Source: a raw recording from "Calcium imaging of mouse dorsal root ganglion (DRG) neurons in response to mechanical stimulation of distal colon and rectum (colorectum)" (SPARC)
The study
Mouse colorectum, spinal nerves and attached dorsal root ganglia (DRG, T12 to S1) are kept alive ex vivo in Krebs solution at 32–34°C. The collection was made to record how DRG neurons respond to colorectal distension, mucosal shear and chemical stimuli, and in which ganglia responding neurons lie.

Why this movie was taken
It is one recording of many, not chosen for what it shows. It films the L6 DRG of mouse 20200321 (male, 23 weeks, zymosan group) in widefield. VGLUT2 sensory neurons express GCaMP6f, brighter when calcium rises. The file name indicates mucosal shear (fluid flow along the colorectal lining); onset times are not recorded. Only a small share of the neurons serve the colon. Top: fluorescence as deposited, reduced in size. Bottom: the same field aligned, showing each spot's rise over baseline relative to its surroundings (black none, white 4%), lightly smoothed; it hides field-wide changes, and focus shifts, movement or debris can light it up. Rings or crescents during shifts are probably dust on the optics. 175 frames, 0 to 34.8 s, one kept in 12, so brief events can be missed. Scale not recorded.

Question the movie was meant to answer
Do any neurons in this ganglion change calcium during the recording with mucosal shear, and if so, which and when?

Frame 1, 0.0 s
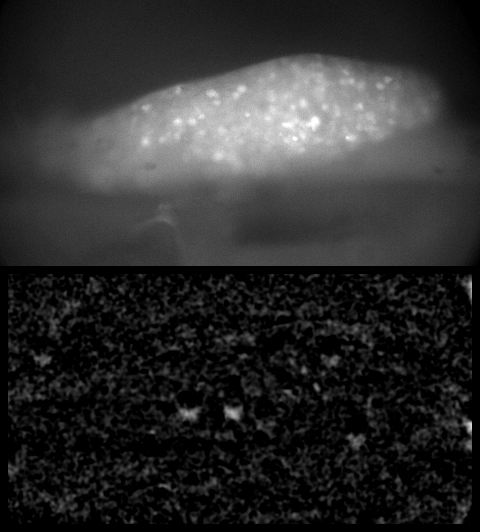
The L6 dorsal root ganglion holds the cell bodies of sensory neurons, each of which sends one axon branch to the periphery and one to the spinal cord. In mice, L6 is a main source of pelvic nerve afferents to the distal colon and rectum, but most of its neurons serve other targets. Fluid shear along the lining should deform mucosal endings and probably opens mechanosensitive channels there. If the resulting spikes invade the soma, voltage-gated calcium channels open and GCaMP6f brightens, typically rising within a fraction of a second and decaying more slowly. The recording therefore asks which somata receive spikes from the gut. Zymosan is commonly used to sensitise colorectal afferents, but one ganglion without a control cannot show that effect.

At the start the ganglion looks at rest. Dozens of round somata stand out against a hazy glow from out-of-focus neurons and neuropil, and their uneven brightness probably reflects differences in GCaMP expression, depth and resting calcium, so a bright cell is not necessarily a firing one. No soma shows a convincing rise over baseline: the strongest signals are crescents paired with dark patches, as dust would produce when the field shifts. Whether shear has begun cannot be told.

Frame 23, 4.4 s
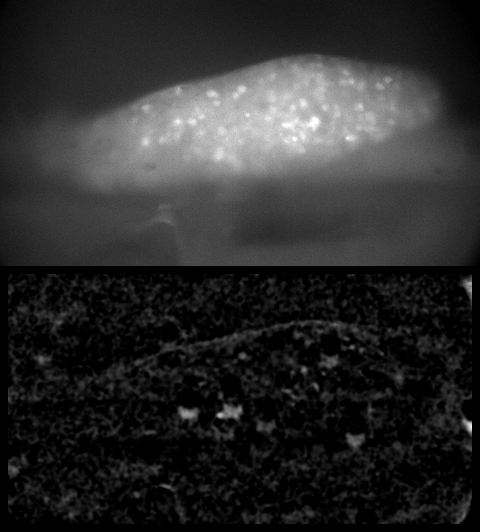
One small neuron near the ganglion's lower margin is probably firing in bursts, while most of the L6 population stays quiet. Its local fluorescence steps up at about 0.8 s and again at 1.6 s, sags by 2.8 s, reaches roughly 12% over the opening level at 4.0 s, then slips back slightly by 4.4 s. Each step takes only a few tenths of a second, as when a few spikes or a short burst let calcium into a soma faster than pumps and exchangers clear it. The spot is about two thirds as wide as a typical resting soma here, which would suit a small neuron lying among the bright somata.

Movement explains it poorly: the ganglion shifts by only a few hundredths of a soma's width, enough to light the edge and some flecks, but the tissue around the spot stays level. A dust mark touches it but does not change. The preparation is otherwise still, so nothing shows that shear has begun. This could be ongoing firing unrelated to the stimulus, as seen in ganglia of mice with inflamed tissue (PMC11017743), and the cell may serve another organ.

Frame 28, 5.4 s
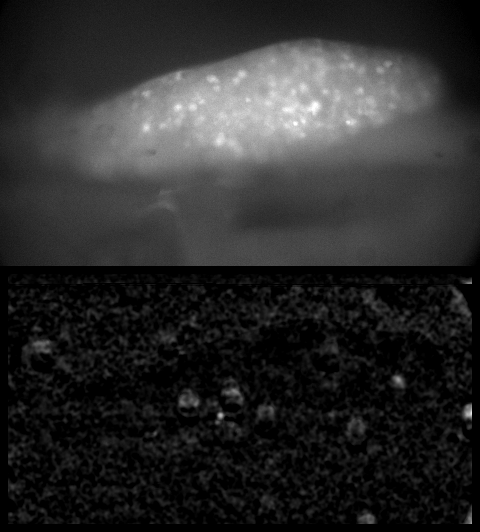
A second sensory neuron gives a brief calcium rise, and then the whole preparation is abruptly displaced. Near the far right end of the ganglion, a soma-sized spot brightens between 4.4 and 4.8 s and loses about half of that gain by 5.0 to 5.4 s. The tissue is still while it rises, so this fits a short burst of spikes loading the soma, followed by the start of clearance. Its soft outline and lack of a bright resting soma suggest a deep or weakly expressing cell. The small lower-margin cell stays raised.

Between 5.0 and 5.4 s the ganglion moves by nearly two soma widths. After alignment both spots stay with the tissue while the dust marks jump away, and the edge signal and the flecks vanish, so those were motion. The movement probably marks the start of flow: other shear recordings also begin with a sudden shift after still seconds, and distension recordings of this ganglion shift at each pressure step. If so, shear did not start either cell, since the far-right burst began more than half a second earlier; spontaneous firing is likelier for both.

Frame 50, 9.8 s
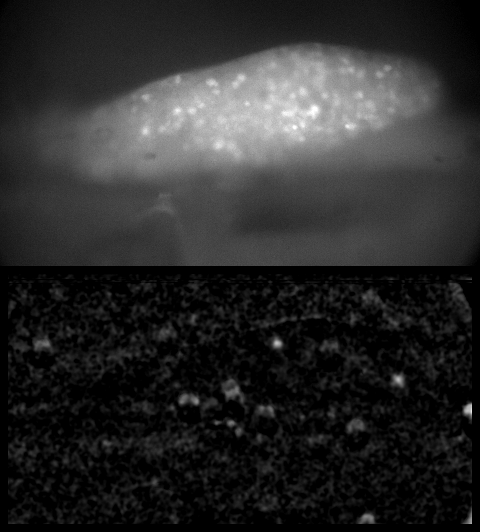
Shear flow has probably begun: one new sensory neuron switches on, a second fires harder and a third falls silent. Since 5.4 s the ganglion has been swinging by about a soma's width, roughly twice a second as sampled here. That suits pulses of pumped flow better than gut contractions, since mouse colonic motor complexes recur about every 1 to 3 min (PMC4021129), though the source is not visible.

The upper-margin neuron is silent until 5.6 s, rises from 5.8 s to a plateau by 6.2 s, and holds it to 9.8 s. Its onset follows the first displacement by about 0.6 s. The far-right neuron climbs again from 5.6 s, peaks near 8.4 s and is well past its peak by 9.8 s. GCaMP6f usually decays within a second or so of a brief burst, so rises this long suggest continued spiking. The small lower-margin cell stays raised until 6.6 s, drops suddenly, and is back at its opening level by 9.6 s, as if its firing stopped and calcium was cleared.

All three follow smooth, different courses while the tissue swings, which favours calcium over movement. Flow could drive the two risers, though nothing here identifies them as colonic.

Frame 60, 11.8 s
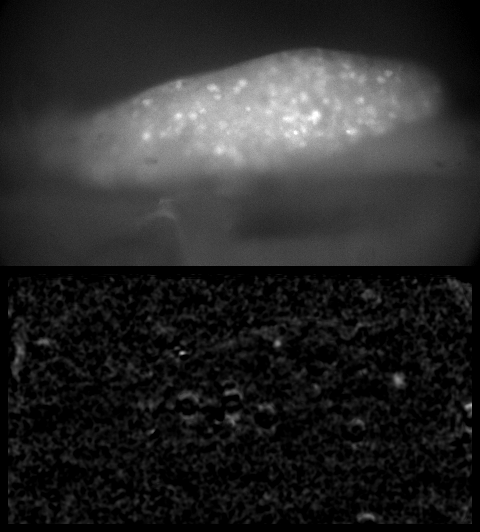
Calcium is now falling in both neurons that were still raised, while one small cell between them fires briefly. The upper-margin neuron holds its plateau until about 10.8 s, then loses over a third of it by 11.8 s. The far-right neuron, already past its peak, declines more gradually to less than half of its maximum. When spikes slow or stop, pumps, exchangers and intracellular stores clear calcium from the soma and GCaMP6f dims. Overlapping falls could reflect adapting endings, weakening shear or the end of spontaneous bursts.

A small spot between these two neurons, about half a soma wide, is raised from around 9.4 s, strongest from 10.2 to 11.0 s, and about half gone by 11.8 s. It keeps its place in the tissue while the ganglion swings, so it is better explained as a short burst in a small or deep cell than as debris.

The swinging continues throughout, so the ganglion's position at any one moment says little. A tiny fleck on the upper-left margin from about 10.4 s lies along the moving edge and is probably motion.

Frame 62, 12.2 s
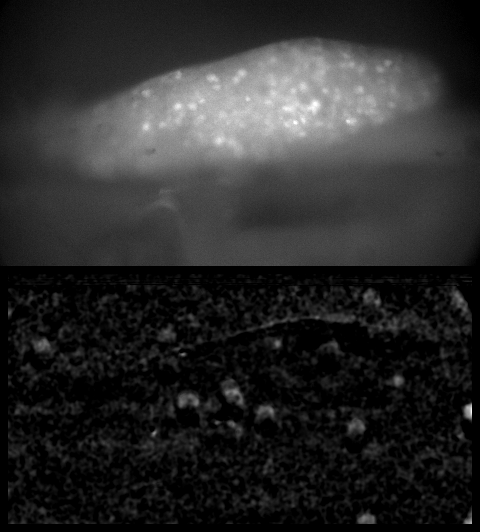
The ganglion is still swinging, and no further sensory neuron joins in. It slides by a little more than a soma's width within 0.4 s, taking the tissue below with it. This is one stroke of the to-and-fro movement under way since 5.4 s rather than a separate tug, but the strokes are now slower. Pulsing flow transmitted along the attached nerves is the likeliest driver, though it is not visible. The soma-sized patches that brighten are probably not responding cells: most are paired with dark areas, similar ones appear outside the ganglion, and they strengthen together as the tissue moves, as dust marks would.

The far-right neuron keeps a modest calcium rise with no measurable drop across the stroke, so its smaller appearance at 12.2 s comes from the movement and not from faster clearance. The upper-margin neuron still holds about half of its earlier plateau, so its calcium has not returned to baseline. Neither cell brightens with the stroke, so movement of the ganglion itself does not visibly excite them.

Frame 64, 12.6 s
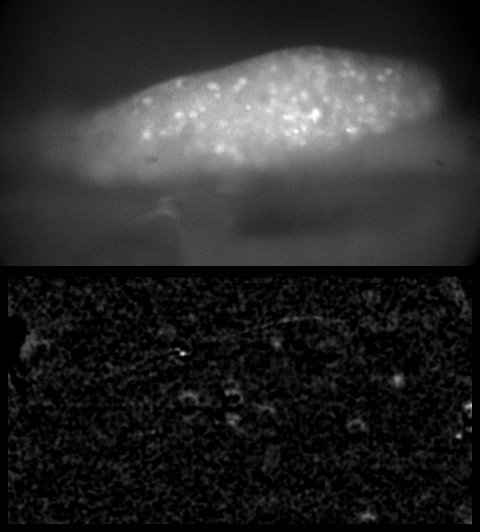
The ganglion makes the return stroke of its swing, and no new sensory neuron joins in. It moves back by about a soma's width, mostly between 12.4 and 12.6 s, as it has done repeatedly since 5.4 s, so this fits continuing pulses of flow better than a single passing tug. The soma-sized patches shrink together to thin crescents in that same step. Calcium clearance in separate neurons would be unlikely to end so synchronously, so this strengthens the case for dust.

The far-right neuron remains slightly raised and essentially level through the stroke, so its changes in apparent size follow the movement. Its calcium is clearing slowly, perhaps with residual firing. The upper-margin neuron is also still partly raised, though its level is hard to read during such fast movement. The sharp fleck at the upper-left margin brightens, but it is smaller than a soma and lies along the moving edge, so it is probably motion.

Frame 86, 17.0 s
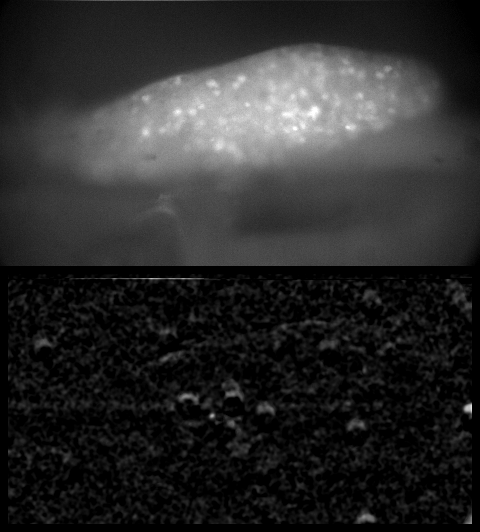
The swinging stops at about 13.8 s and the two larger responders quieten, while two small cells begin to fire. The ganglion comes to rest about one soma's width from where it started, then only creeps, so flow has perhaps become steady rather than ended. The far-right neuron reaches baseline between 14.0 and 14.8 s, about 10 s after its first rise. The upper-margin neuron still holds over a third of its plateau at 14 s and fades slowly, nearing baseline by 17 s. Their spiking has probably slowed or stopped, letting pumps and exchangers clear the remaining calcium. Adapting endings, weaker shear or the end of spontaneous bursts could each explain this.

A small spot emerges near the lower margin from about 15.2 s and is clear by 16.8 s. It lies about a soma's width from the first candidate and so is probably a different cell. It is under half a soma wide, but it brightens while the tissue moves less than a fifth of a soma's width, which favours calcium over motion. The small spot between the two larger responders rises again from about 16.2 s. The sharp upper-left fleck vanishes by 14.0 s, supporting motion.

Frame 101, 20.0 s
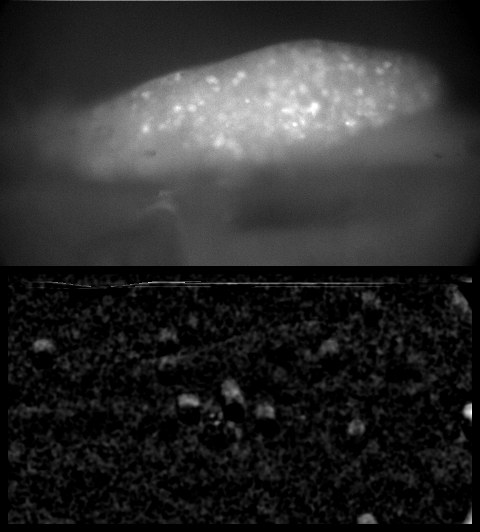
The two small cells finish their bursts and the larger responders stay quiet. The small lower-margin spot peaks around 17.6 s, has lost about half of its rise by 18.8 s and is weak by 20.0 s, a rise and fall over some 4 s that fits a short run of spikes followed by calcium clearance. It fades into tiny flecks in the rise map as it nears baseline. The small spot between the two larger responders holds until about 19.0 s, then falls abruptly. The far-right neuron is at baseline and the upper-margin neuron close to it, so neither fires in a regular rhythm at this timescale. Their endings could have adapted or shear could have weakened, and firing too sparse to lift somatic calcium would go unseen.

The preparation meanwhile drifts slowly, by roughly half a soma's width, mostly after 18.4 s. The soma-sized patches thicken together with their dark partners, including those outside the ganglion, so they again report movement, not recruitment of afferents. The first candidate begins to brighten only at 20.0 s, as the movement quickens, so it cannot yet be read as firing.

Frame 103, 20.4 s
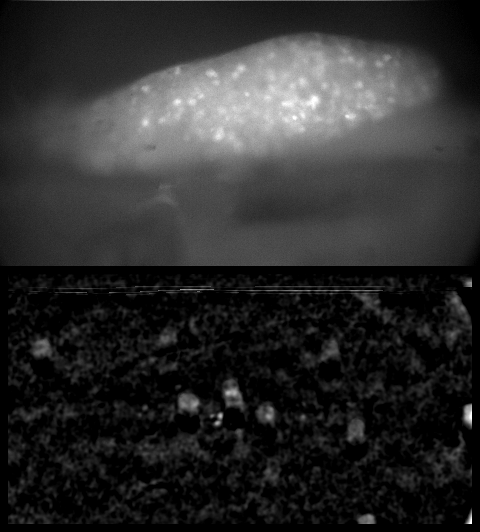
The preparation is being displaced again, and no sensory neuron convincingly joins in. The ganglion and the tissue below it shift together by most of a soma's width in 0.4 s, in two similar steps and much faster than the preceding drift. A renewed tug from gut contraction or flow could do this, though nothing here identifies the source. The far-right and upper-margin neurons stay at baseline, so this movement does not visibly re-excite them; weak or delayed firing could still be missed.

The flecks near the lower margin sharpen by 20.4 s, but they remain several points smaller than a soma, squeezed between dust marks that also change shape with the shift. Calcium entering the first candidate should brighten its cell body as one, so this further favours motion or dust over renewed firing.

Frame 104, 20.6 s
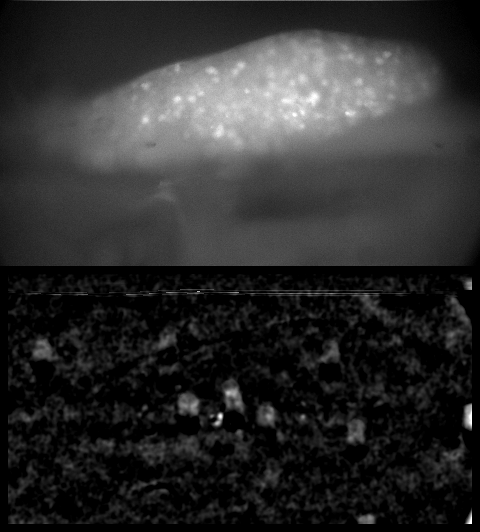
The ganglion is still being carried in the same direction, and no sensory neuron convincingly responds. Somata, ganglion margin and the tissue below all move by a further third to half of a soma's width in 0.2 s, similar to each of the two preceding steps. The tug has therefore lasted about 0.6 s without yet slowing or reversing. That would suit a sustained pull, perhaps from gut contraction or flow, but the source is not visible.

The flecks near the lower margin brighten and partly merge into a small curved shape around a dark centre. Calcium spreading through the first candidate should fill its cell body, so a bright rim beside a dark core fits displaced dust or fine texture better than firing. The far-right and upper-margin neurons stay at baseline, so the continuing movement has not visibly re-excited either, though a delayed or weak response remains possible.

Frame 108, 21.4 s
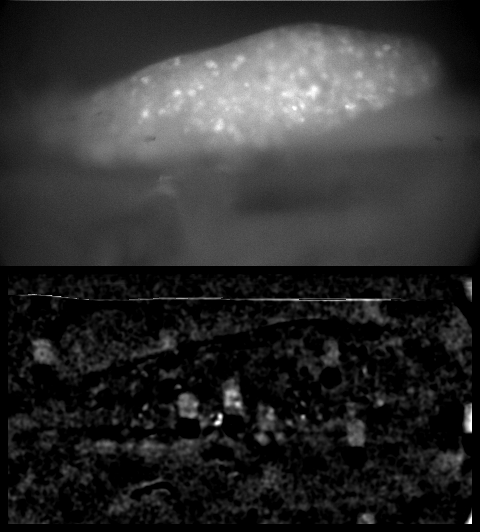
The ganglion is still being pulled the same way, but the movement is slowing, and a lower-margin cell may be starting to respond. The tissue travels about another three quarters of a soma's width in 0.8 s, in steadily smaller steps, as if the pull is being balanced by tension in the attached nerves and roots.

Two faint patches emerge at the lower margin from about 21.0 s and strengthen by 21.4 s. Part of this is tilt: cells near the lower margin come into sharper focus while those in the upper right soften slightly, and flecks appear among many other somata at the same time. The stronger patch, however, is soma-sized and brightens steeply while the tissue beside it does not, so a weak calcium rise there is possible. The small spot between the upper-margin and far-right neurons also brightens again.

The curved bright spot stays beside the first candidate's position and lies over bright somata that sharpen with the same movement, so it cannot yet be read as renewed spiking. The far-right and upper-margin neurons show no new rise.

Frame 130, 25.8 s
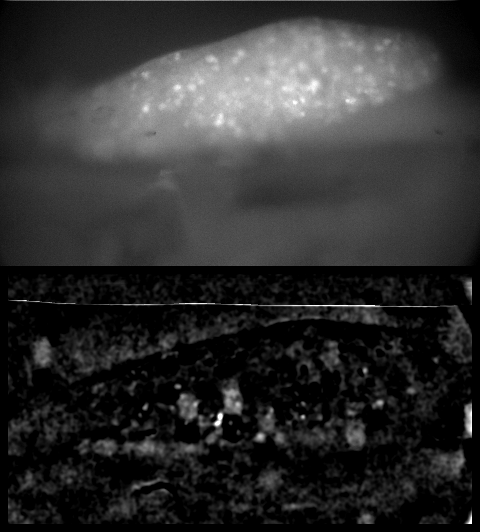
The upper-margin neuron fires again briefly, a lower-margin neuron probably fires as well, and the first candidate becomes active once more. The upper-margin spot rises from 21.6 s, peaks near 22.4 s and is gone by about 24.4 s. It lies on the same soma that held the long rise earlier, so that neuron can be re-excited. This response is a short burst, which would suit an ending adapted by the first one.

The stronger lower-margin patch is high by 21.6 s, stays so to 22.8 s, then decays to a weak remnant by 25.8 s. Its neighbour shows no such course, and the local focus does not worsen as it dims, so a short burst followed by clearance is more likely than tilt. The first candidate dips to a minimum at 23.2 s and climbs steadily to a high level by 25 s, while the bright soma beside it stays level. Focus or displacement would change both, so this is probably renewed calcium entry. The small spot between the two larger responders stays raised.

The ganglion moves about two thirds of a soma's width further, then almost stops by 24.4 s, so the pull is probably now held by tension. The movement could have excited these cells, or flow could have.

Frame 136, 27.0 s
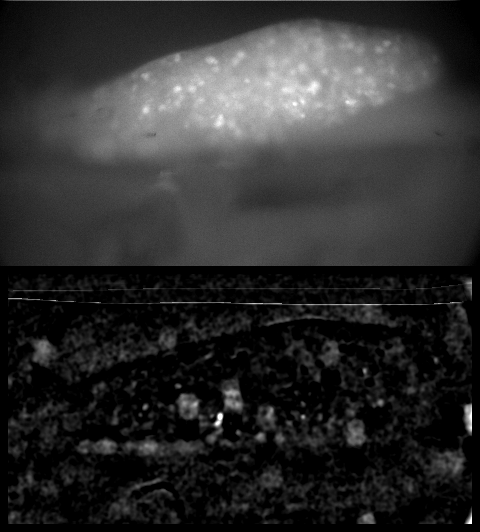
Most of the ganglion is quiet, but the small first candidate near the lower margin stays strongly raised and level. Its calcium must be held up by continued spiking if this is calcium, since the signal of a finished burst should be clearing. No new sensory neuron convincingly responds. The lower-margin neuron that probably fired around 22.8 s keeps only a weak remnant, too small to tell from an offset left by the displacement.

The small spot between the upper-margin and far-right neurons also remains raised, though less than before. Other flecks among the somata weaken over the same second while the ganglion drifts back by only a fraction of a soma's width, so a slight return of focus or position explains those most simply. The far-right and upper-margin neurons show no new rise, so the displacement is not sustaining firing in either.

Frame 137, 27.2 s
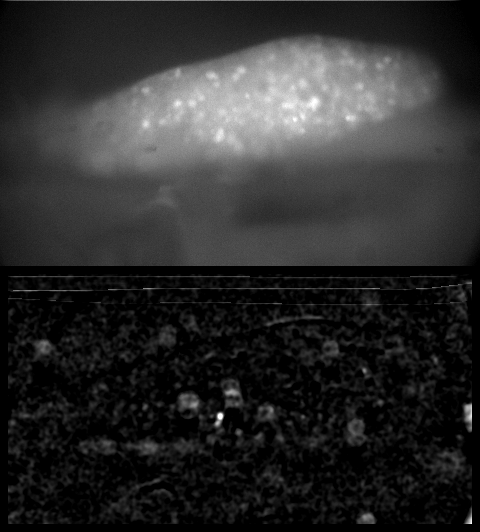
The ganglion is abruptly released, and no new sensory neuron convincingly responds. It travels about two soma widths in 0.2 s toward its starting position, with the tissue below following. The movement comes 22 s after the first sudden displacement, and displacement also lasts about 22 s in two other shear recordings of this study, so this probably marks the end of flow.

The return tests the remaining signals. The two lower-margin patches nearly vanish in the rise map within this single step, as do many small flecks among other somata, so what was left of them was probably mostly displacement or defocus. This does not exclude the earlier burst near 22.8 s, which decayed while the ganglion was almost still.

The first candidate behaves differently. It stays bright through the jump, while the bright soma beside it loses most of its apparent rise in the same step. Misalignment or focus should have changed both, so calcium still raised in a small cell is now the better explanation.

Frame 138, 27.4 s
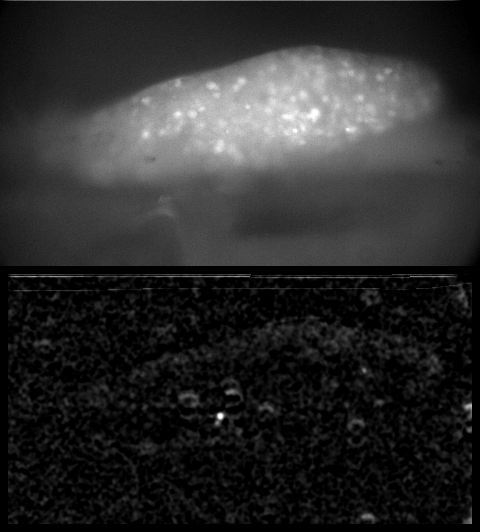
The ganglion is still springing back, and no new sensory neuron convincingly responds. It moves a little over one more soma's width in the same direction, about two thirds of the preceding step, with the tissue below following, so the pull is still releasing but more slowly. The soma-sized patches thin to crescents as it nears its earlier position, as dust marks should. A faint haze spreads across the upper part of the ganglion at once, which suits a slight tilt or focus change better than many neurons firing together.

The spot at the first candidate's position becomes one compact, isolated point that stays with its place in the tissue. It remains about as bright as before the release, although the ganglion has moved by some three soma widths since. This strengthens the case for calcium in a small neuron whose firing outlasts the pull, although its size leaves a partly visible cell or another small fluorescent structure possible.

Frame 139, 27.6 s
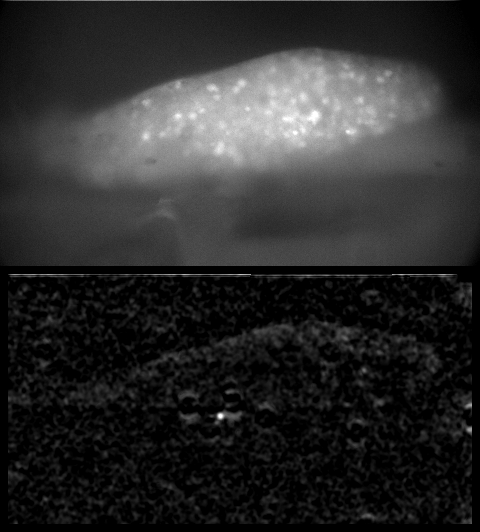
The ganglion is still relaxing toward its earlier position, but the recoil is nearly spent, and no new sensory neuron convincingly responds. Somata, margin and the tissue below move together by only about a quarter of a soma's width, after roughly two widths and then a little over one in the preceding steps. This slowing is what soft, damped tissue would show as tension in the attached nerves and roots runs down. The haze in the upper ganglion now gathers along its margin, supporting a tilt or focus change rather than many neurons firing.

The small spot at the first candidate's position keeps about the same brightness while the dust crescents around it change shape. The ganglion passed through this same position around 13 s, when that spot was at its low level, so position alone does not make it bright. A sustained calcium rise is therefore favoured. The far-right and upper-margin neurons show no clear renewed rise, so the recoil has not strongly re-excited them.

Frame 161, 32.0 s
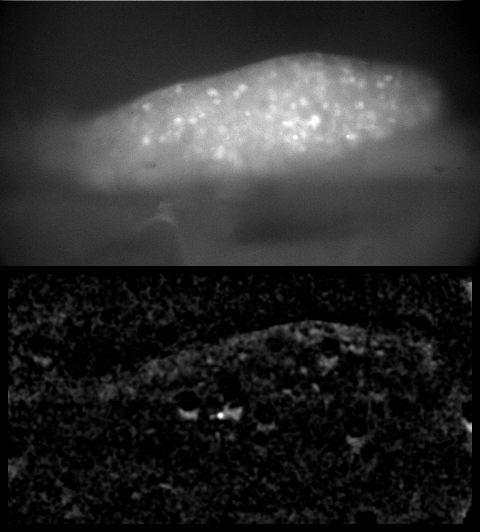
The ganglion settles into near stillness, and the small first candidate near the lower margin stays raised alone. Somata, margin and the tissue below shift together by a little over half a soma's width, about half of it before 28.4 s, then barely creep for more than 3 s. The nerves and roots have probably reached a new balance of tension, since the dust marks thicken and then hold steady.

The spot neither brightens nor clearly decays from 28.4 to 32.0 s. Calcium from a finished burst should be clearing by now, so if this is calcium the cell must be firing steadily or clearing calcium unusually slowly. A fixed offset is less likely, because the spot was at its low level when the ganglion sat at similar positions before. Firing that outlasts the probable end of flow suggests it is not simply driven by shear.

The small spot between the upper-margin and far-right neurons decays over the first seconds and is near baseline by 31 to 32 s, consistent with clearance after firing. Tiny flecks in the upper-right half are smaller than somata and probably reflect slight defocus. The far-right and upper-margin neurons show no clear renewed rise.

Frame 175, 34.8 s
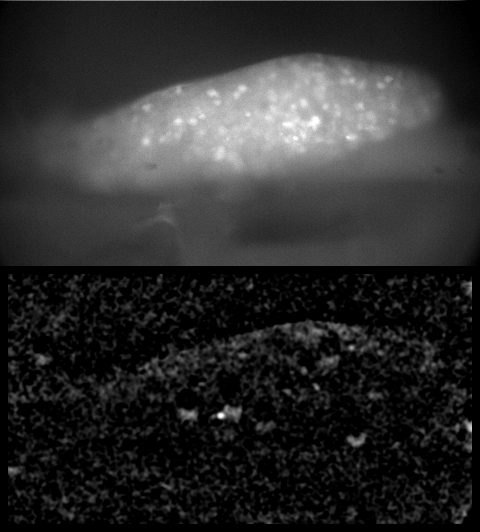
The ganglion ends the recording quiet apart from the small first candidate, which stays raised and level while the tissue barely moves. The ganglion is now almost exactly where it began, yet this spot is about 12% brighter than at 0.0 s and its surroundings are unchanged, so displacement or alignment cannot account for it. Steady firing of a small neuron is the likeliest reading. The extra speckle at 34.8 s covers tissue and background alike, so it is noise.

Over the whole movie, the best-supported responses are the upper-margin neuron (5.8 s to about 17 s, and again near 22.4 s), the far-right neuron (a burst at 4.4 s, then a larger rise to about 14 s) and the first candidate (0.8 to about 9 s, and from about 23 s to the end). A lower-margin neuron probably fired near 22.8 s, and two smaller spots rose and fell.

Displacement from 5.2 to 27.2 s probably marks the flow. Only the upper-margin neuron has a clear onset just after it began, and a soma at the same place also fires at every distension step in two other recordings of this ganglion, so it is probably a colorectal afferent. The others cannot be assigned to shear.

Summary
The L6 ganglion houses sensory somata whose peripheral endings, in a minority, lie in the colorectum. Spikes reaching a soma open calcium channels and brighten GCaMP6f; clearance then dims it. Most somata showed no detectable change. The preparation was still until 5.2 s, jumped by about two soma widths, swung roughly twice a second until about 13.8 s, was pulled further from 20 s, and sprang back at 27.2 s. Displacement lasts about 22 s in two other shear recordings too, so this probably marks the flow, pulsing at first.

An upper-margin neuron rose 0.6 s after the first displacement, held a plateau to about 10.8 s, decayed slowly to near baseline by 17 s, and fired again briefly near 22.4 s. A far-right neuron burst at 4.4 s, before the displacement, rose higher to a peak near 8.4 s and was at baseline by about 14 s. A small lower-margin cell stepped up from 0.8 s, fell silent between 6.6 and 9.6 s, and was strongly raised from about 24 s to the end. A larger lower-margin neuron probably fired near 22.8 s.

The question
Yes, a few neurons changed calcium, and one is plausibly tied to the colorectum. The upper-margin neuron's onset follows the probable start of flow, and in two distension recordings of the same ganglion a soma at the same place rises at every pressure step. Responding to both stimuli would match the muscular-mucosal class described in this ganglion (PMC6513768), although flow could also have distended the gut. The far-right and small lower-margin cells were active before flow probably began, so shear did not start them, though it may have driven the far-right cell's second rise. The larger lower-margin response is probable but overlaps movement. Two smaller spots, near the lower margin (about 15 to 20 s) and between the two main responders (around 10, 17 and 21 to 29 s), probably also carry calcium, because each rises and falls at one place in the tissue. Stimulus times were not recorded, so every link to shear is inferred.

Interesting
1. The upper-margin neuron gave a plateau of about 5 s early in the probable flow and only a short burst when the pull increased after 20 s. This could be a slowly adapting ending, or one that followed the early pulses. I am confident of the time course, less of the cause. Timed, repeated flow with pressure recorded in the gut would separate shear, distension and tugging.

2. The small lower-margin cell fell silent soon after the displacement and stayed raised after the release. It was about 12% brighter at the end than at the start, with the ganglion in the same place, so movement explains it poorly. It could be ongoing firing in a small neuron, perhaps one serving another organ; spontaneous activity is known in ganglia of mice with inflamed tissue (PMC11017743). Confidence in calcium is moderate. Blocking spikes in the nerve, and retrograde tracing from the colon, would test this.

3. The ganglion swung by a soma's width for over 8 s and was later pulled by more than four, yet few neurons fired and the recoil recruited none convincingly. Pulling on nerves and roots may excite somata and axons poorly. Confidence is moderate, since movement hides weak responses. Moving the ganglion deliberately without flow would test it, and filming the gut would show whether flow or contraction causes the movement.

